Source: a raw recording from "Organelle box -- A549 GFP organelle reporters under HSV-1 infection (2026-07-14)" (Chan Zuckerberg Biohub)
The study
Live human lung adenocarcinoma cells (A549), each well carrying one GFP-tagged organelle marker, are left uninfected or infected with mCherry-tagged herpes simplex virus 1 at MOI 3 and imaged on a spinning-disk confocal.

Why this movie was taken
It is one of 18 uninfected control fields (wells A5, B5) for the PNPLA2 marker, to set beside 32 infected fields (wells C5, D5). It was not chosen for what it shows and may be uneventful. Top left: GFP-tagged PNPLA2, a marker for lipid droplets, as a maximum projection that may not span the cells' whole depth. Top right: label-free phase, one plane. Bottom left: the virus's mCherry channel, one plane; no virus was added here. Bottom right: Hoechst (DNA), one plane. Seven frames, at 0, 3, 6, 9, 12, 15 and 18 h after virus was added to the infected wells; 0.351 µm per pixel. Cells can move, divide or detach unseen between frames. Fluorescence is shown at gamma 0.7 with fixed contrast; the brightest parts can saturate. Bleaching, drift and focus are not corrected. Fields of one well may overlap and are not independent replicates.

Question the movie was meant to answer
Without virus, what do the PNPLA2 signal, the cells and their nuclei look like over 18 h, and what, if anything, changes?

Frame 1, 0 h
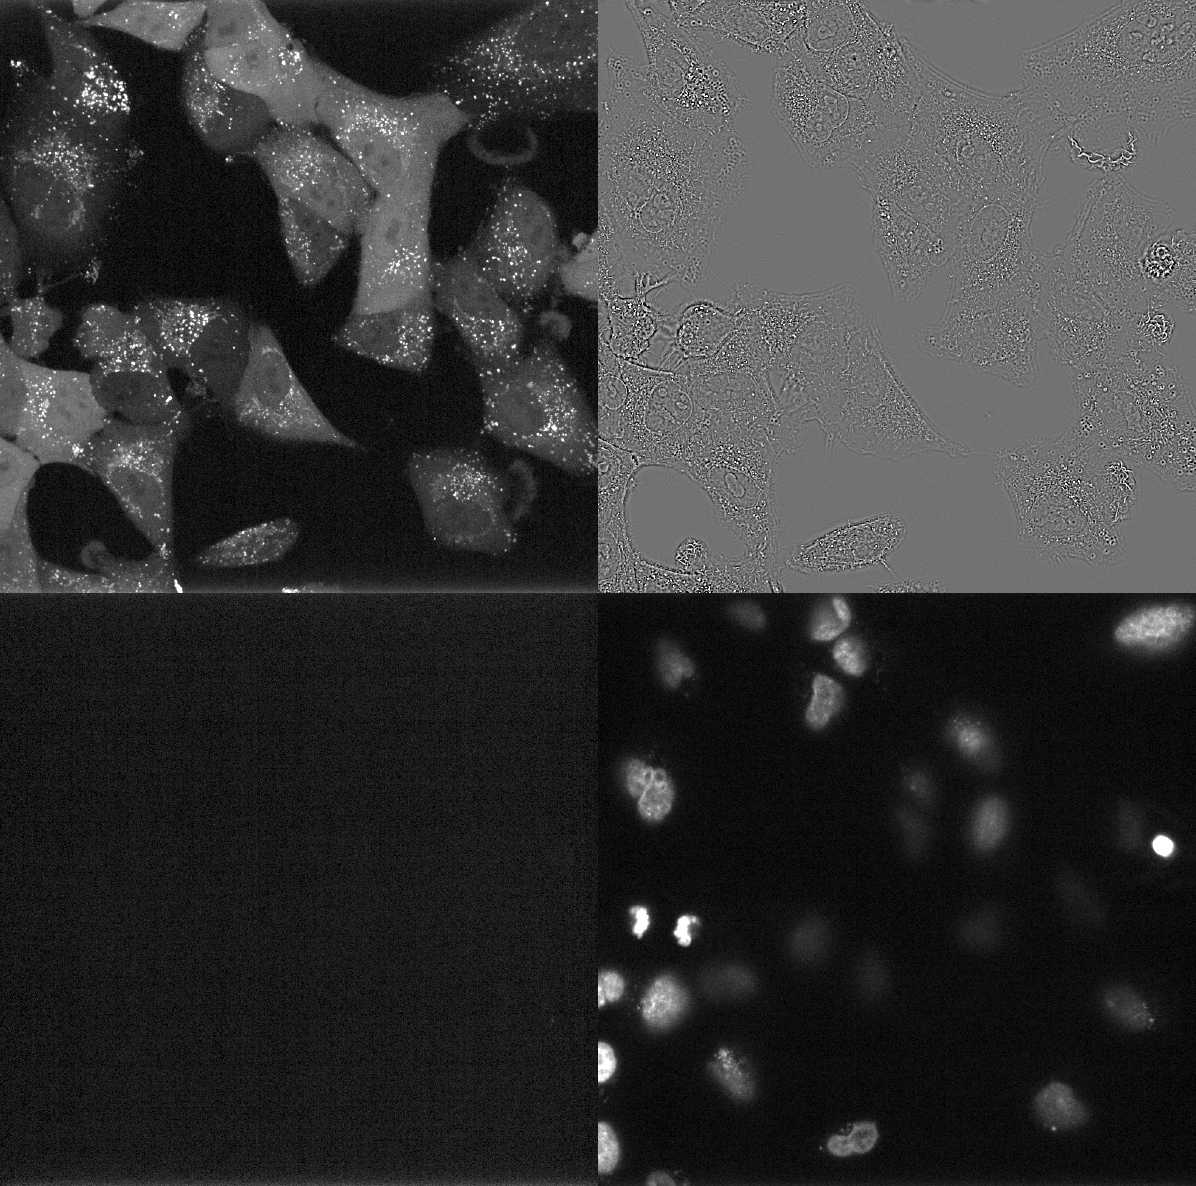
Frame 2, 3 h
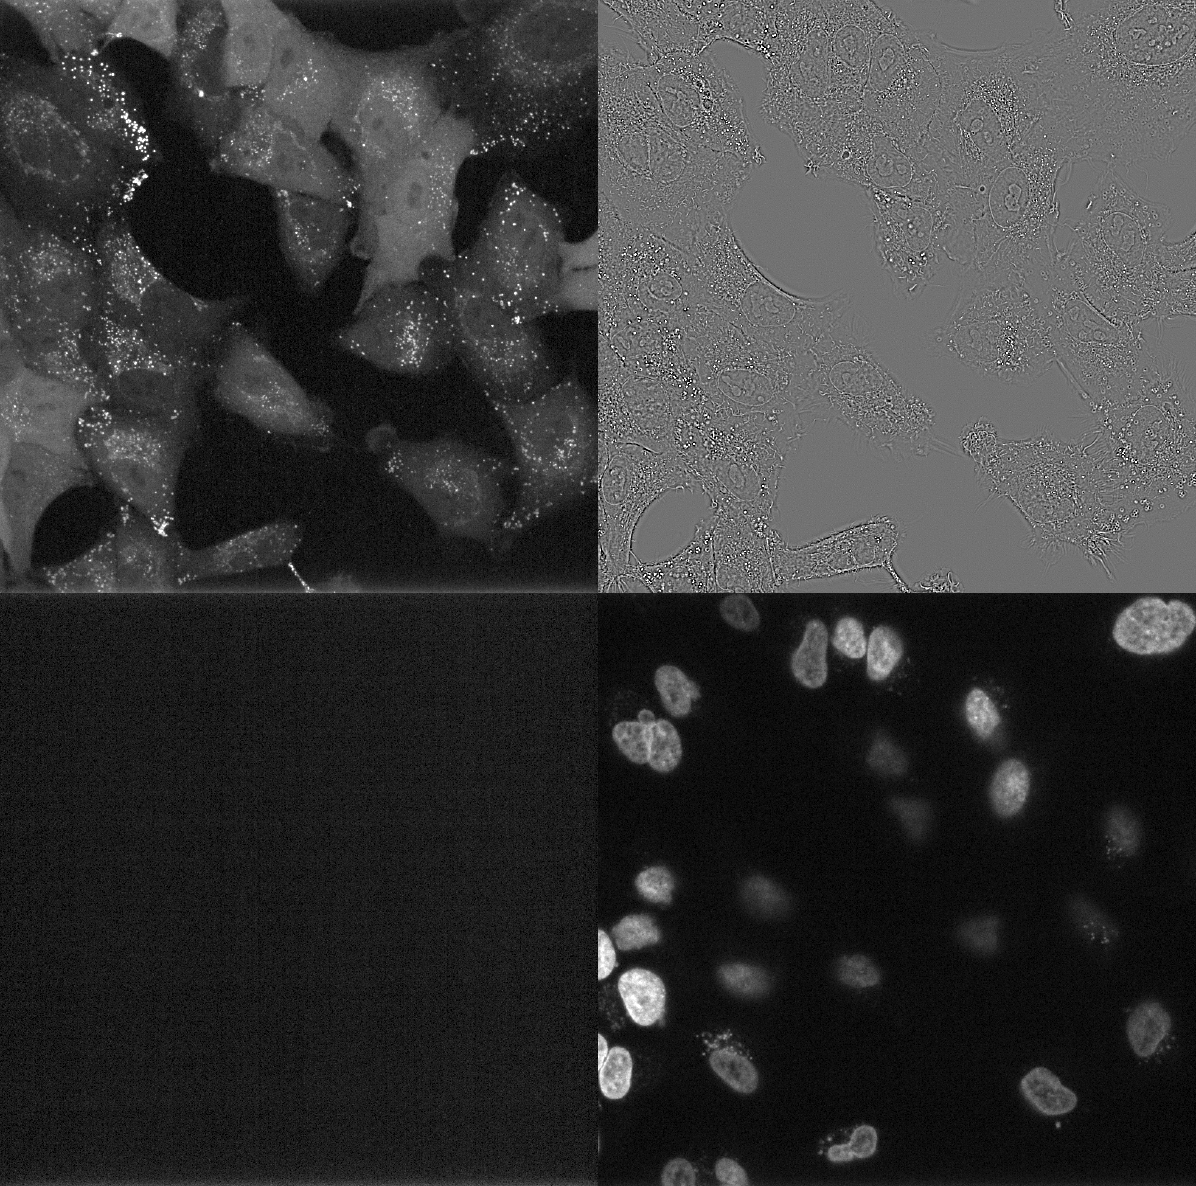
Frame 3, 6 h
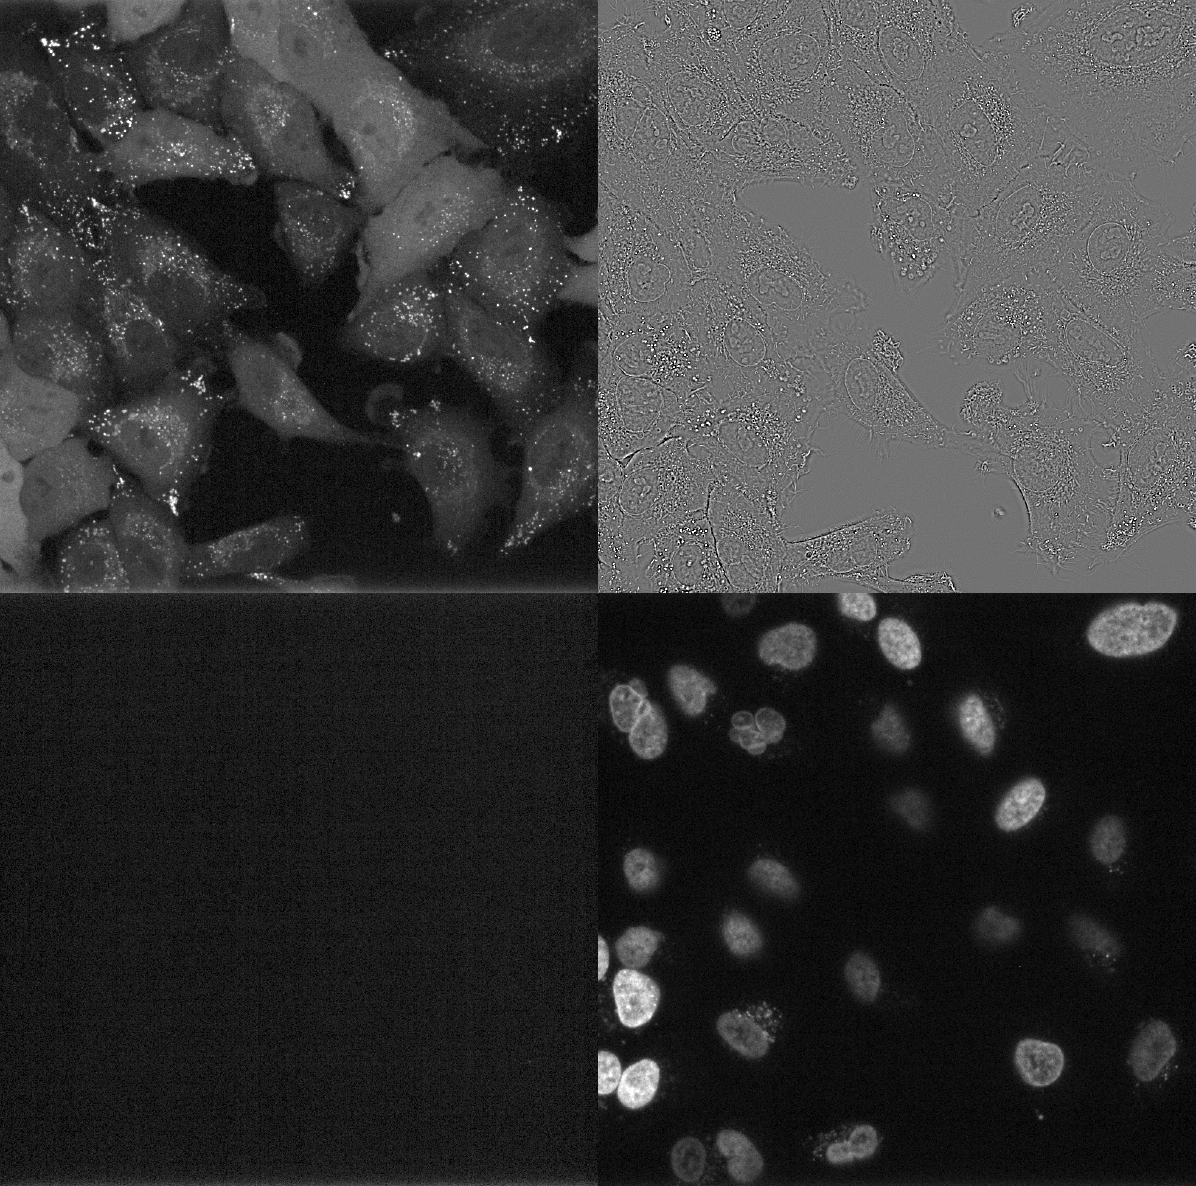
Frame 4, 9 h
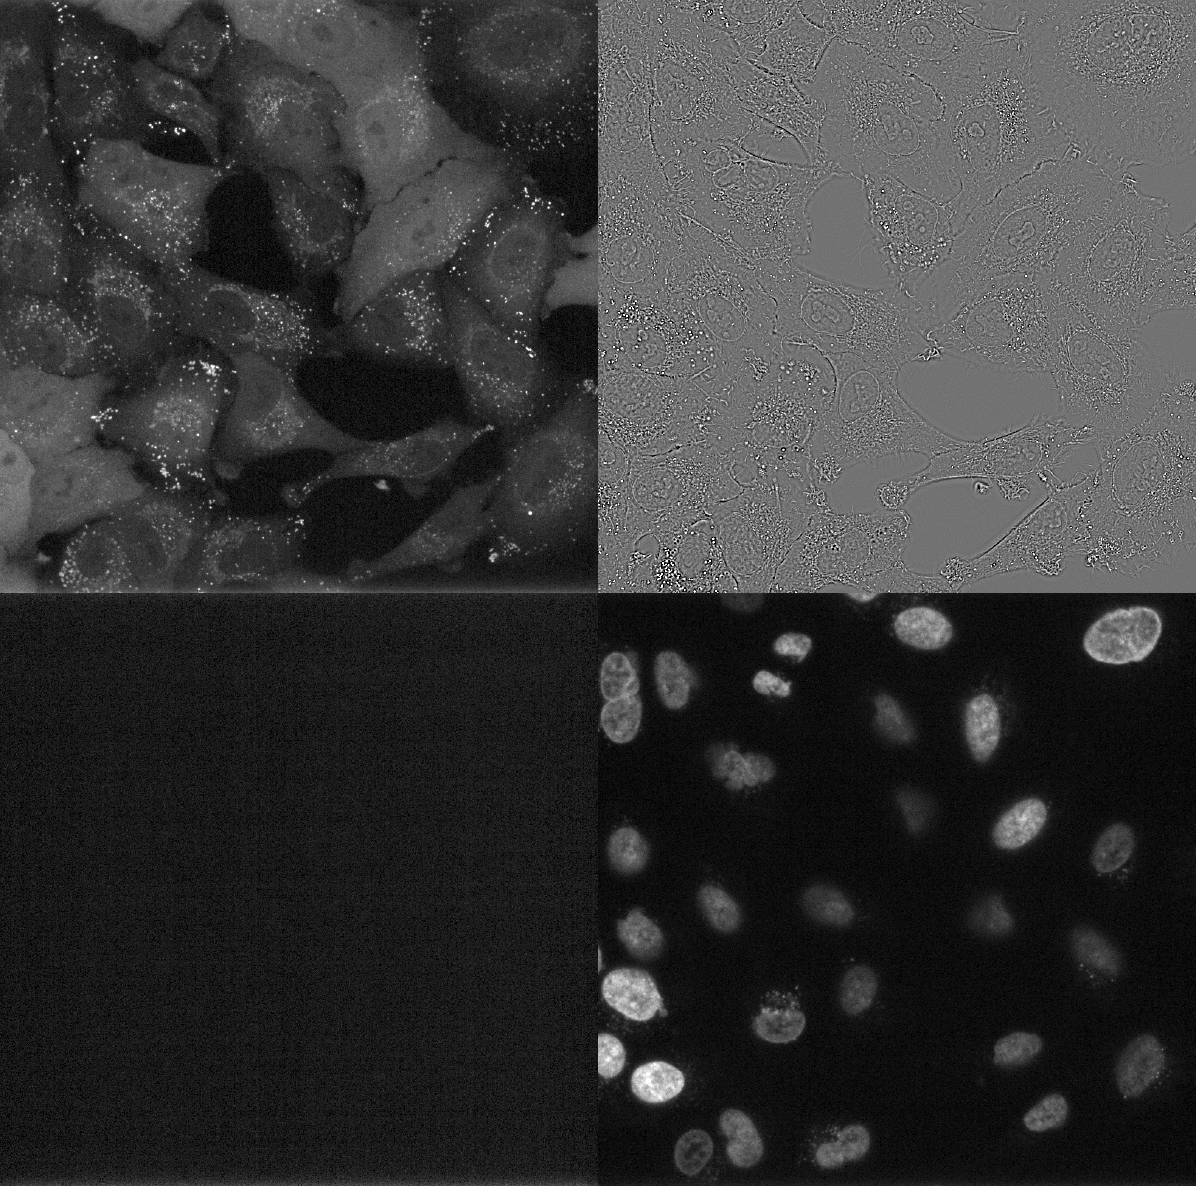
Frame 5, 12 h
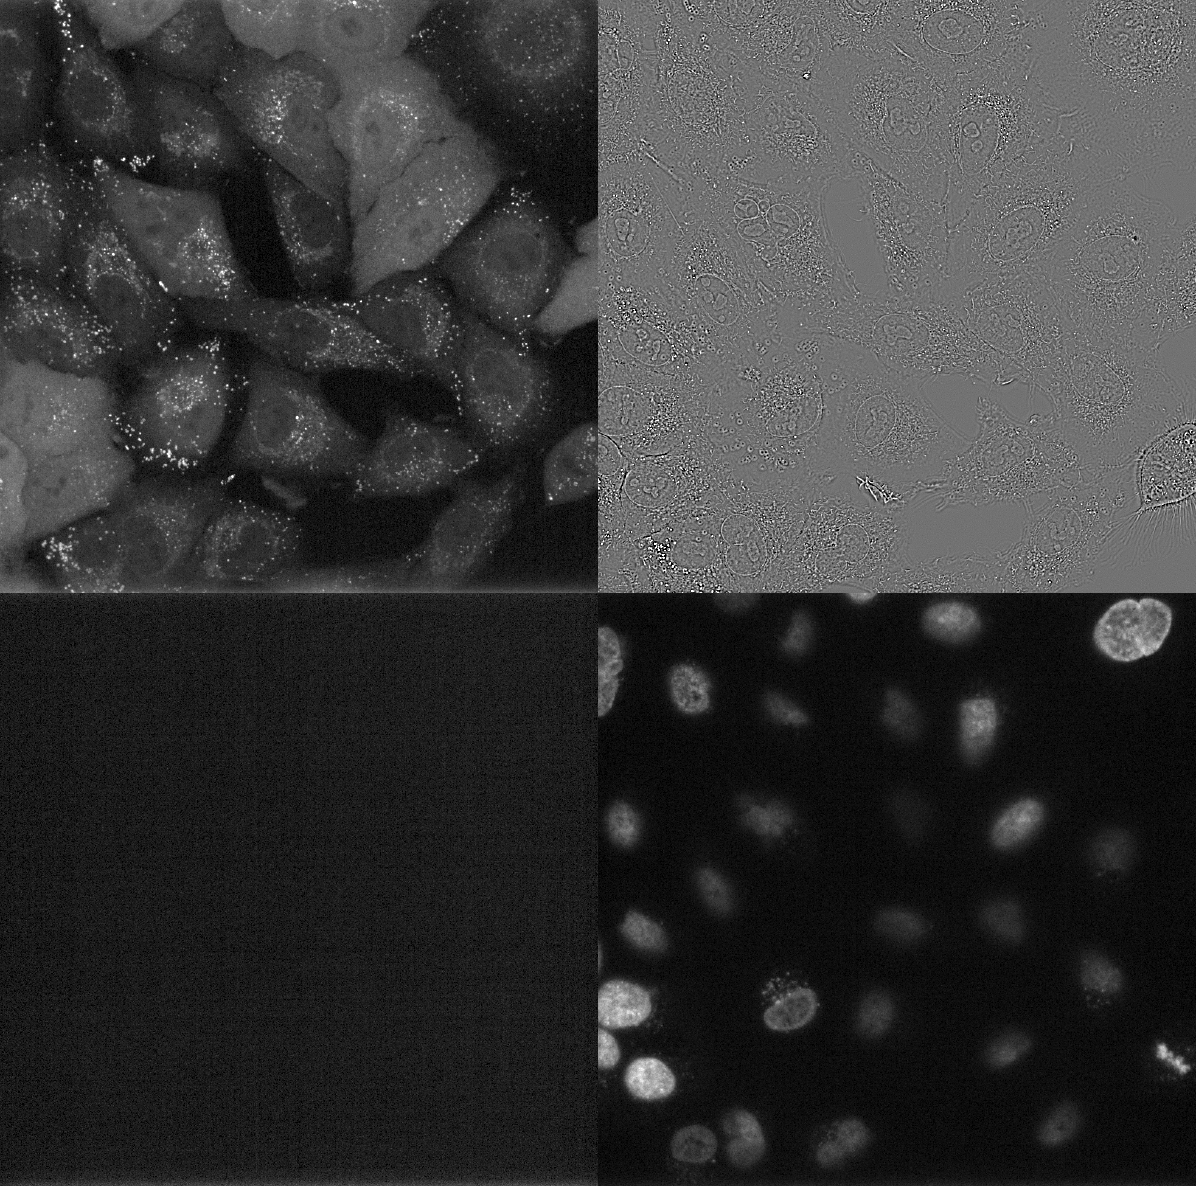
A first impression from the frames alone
Tagged lipase steadily leaves its punctate pool in uninfected cells while the field total holds. Seen: PNPLA2 puncta fade in nearly every cell from 0 to 18 h. By the measurements in the notes, punctate signal falls about 60%, total field signal stays within about 5%, and three other control fields drift similarly. The loss is steepest in the first 3 h. Established: ATGL exchanges between droplet and cytosol, and its lipolysis shrinks droplets. Inference: cells may consume droplets while spreading and dividing, or release lipase from droplets. Two confounds remain. Nuclei sharpen between 0 and 3 h, so the imaged depth probably shifted in the steepest interval. A steady total does not exclude bleaching, because synthesis and incoming cells could offset it. The drift could be mistaken for a viral effect in the infected wells.

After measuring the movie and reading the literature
Lipase dots dim, and soluble lipase dims too
In four fields of uninfected lung cancer cells the bright dots of a fat-digesting enzyme faded by more than half over 18 hours, but the enzyme dissolved in the cells faded too, so the movies do not show it moving from fat droplets into the cell fluid.

What could not be tested comes first: there is no once-imaged well, exposure record, lipid dye or z-stack, so bleaching, droplet lipid and depth coverage stay open.

PNPLA2 (ATGL), the lipase that starts triglyceride breakdown, appears as bright dots, presumably on lipid droplets, over a soluble haze that also fills nuclei. The first reader saw dots fade while the field total held, and suggested that lipase leaves the punctate pool.

The fading is real in the pixels. Punctate signal falls 57% in this field, and per area it is lower at 18 h in 58 of 58 automatically linked cells across four control fields. The dots mostly dim; their number falls only from 1780 to 1538.

The steady total is not evidence of transfer. Cell cover rises from 0.65 to 0.98, one control of four loses 30% of its field total, and soluble GFP falls in 54 of 58 cells, to about 0.7-0.8. A release at constant total should hold or raise it. Since the punctate excess is only about 13% of cell signal, a small hidden release is not excluded.

Does anything specific to the dots remain? Probably. Relative to soluble GFP, per-cell puncta reach 0.64 at 18 h after adjusting for nuclear focus, and 0.56-0.70 when each field is left out. In tracked cells all 11 similar-focus comparisons point down, but only 2 intervals exclude no change. Phase texture at dots falls only slightly, which speaks weakly against droplet shrinkage.

Optics could have produced part of this. The projection may not span the cells. Puncta steps follow Hoechst sharpness at frame level (r=-0.85, 20 non-independent steps), with a small 12 h rebound in four of four fields, and first-frame spots are narrower in six of six movies. The steep first interval is missing in B5_0, whose nuclei blurred then. Yet this cannot carry the trend: cells within a step show almost no such correlation, the joint fit moves the 18 h level only from 0.38 to 0.40, its slope depends on B5_0, and blur in excess of that seen in the main movie costs about 14%. Fixed thresholds exaggerate the loss; saturation slightly hides it.

My reading is a decline of both GFP pools with a modest extra loss at dots. Droplet turnover, dilution, lower expression and bleaching are inferred and unseparated. ATGL exchange and lipolysis are known (PMC11721518); only the size of this untreated drift is new. Infected wells should be compared with time-matched controls: two of two infected fields also show an early fall (x0.81-0.85).

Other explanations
(a) No droplet change: dimming, dilution and optics produce all of it, including the extra punctate loss (about 40%). For: focus-linked steps with a 12 h rebound in 4/4; spots narrower at 0 h than in later frames in 6/6 movies; multiplying frame 1 by 0.72 removes 36% of thresholded signal. Against: a 0.5 px blur, more than the main movie's widening, costs only about 14% of unthresholded signal; focus adjustment hardly changes the 18 h level.
(b) Net release of lipase from droplets into cytosol at a constant total (about 10%). Against: soluble GFP falls in 54/58. Not excluded: punctate excess is only about 13% of cell signal in frame 1, so a release could be hidden by dilution or bleaching.
(c) Bleaching as sole cause: within (a), unlikely alone. Against: soluble GFP is x1.02 and x0.97 over the first interval in infected fields versus x0.85-0.91 in controls, though infected cells contract; puncta fall more than soluble GFP.
(d) Focus shift as sole cause: below 5%, on a check. It may contribute to the steep first interval: B5_0, where nuclei blurred instead of sharpening, lacks that drop (one field). The focus-adjusted 0-3 h level is still 0.73 (leave-one-out 0.48-0.82), and the step regression, on 4 points, gives x0.68 at no focus change.

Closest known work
PMC11721518 (opened in passages) is nearest: GFP-ATGL on droplets in oleate-loaded U2OS cells, bleaching recovery at droplets, and starvation-driven lipolysis. Same: tagged ATGL and droplet turnover. Differs: overexpression, oleate, starvation, other cells. Left as new: only the size of an untreated 18 h drift in this A549 reporter.
PMC9604479 (opened in passages): A549 has many droplets by Oil Red O, and blocking their formation slows growth. Same cell line; fixed cells, no PNPLA2.
PMC8280141 (opened in passages): droplets rise by 8 h of HSV-1 in astrocytes against mock; other cells, no drift in mock cells seen in the passages read.
PMC3669214 (not opened; abstract): GFP-PNPLA2 droplet targeting.

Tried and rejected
Focus as main explanation: suggested by the step correlation, rejected as the main cause after the joint fit. Spot number as evidence of loss: nearly constant. Within-step link of soluble GFP and puncta by cell: none consistent. First run of the focus analysis gave no output and was redone. B5_0 frame 1 cover is overestimated (0.97 then 0.76; gaps visible), so its field-area values at 0 h were not used. Nuclear counts depend on focus, so per-nucleus totals (x0.66-0.96 in 11 pairs) are approximate. Links over 3 h were automatic and not checked by eye.

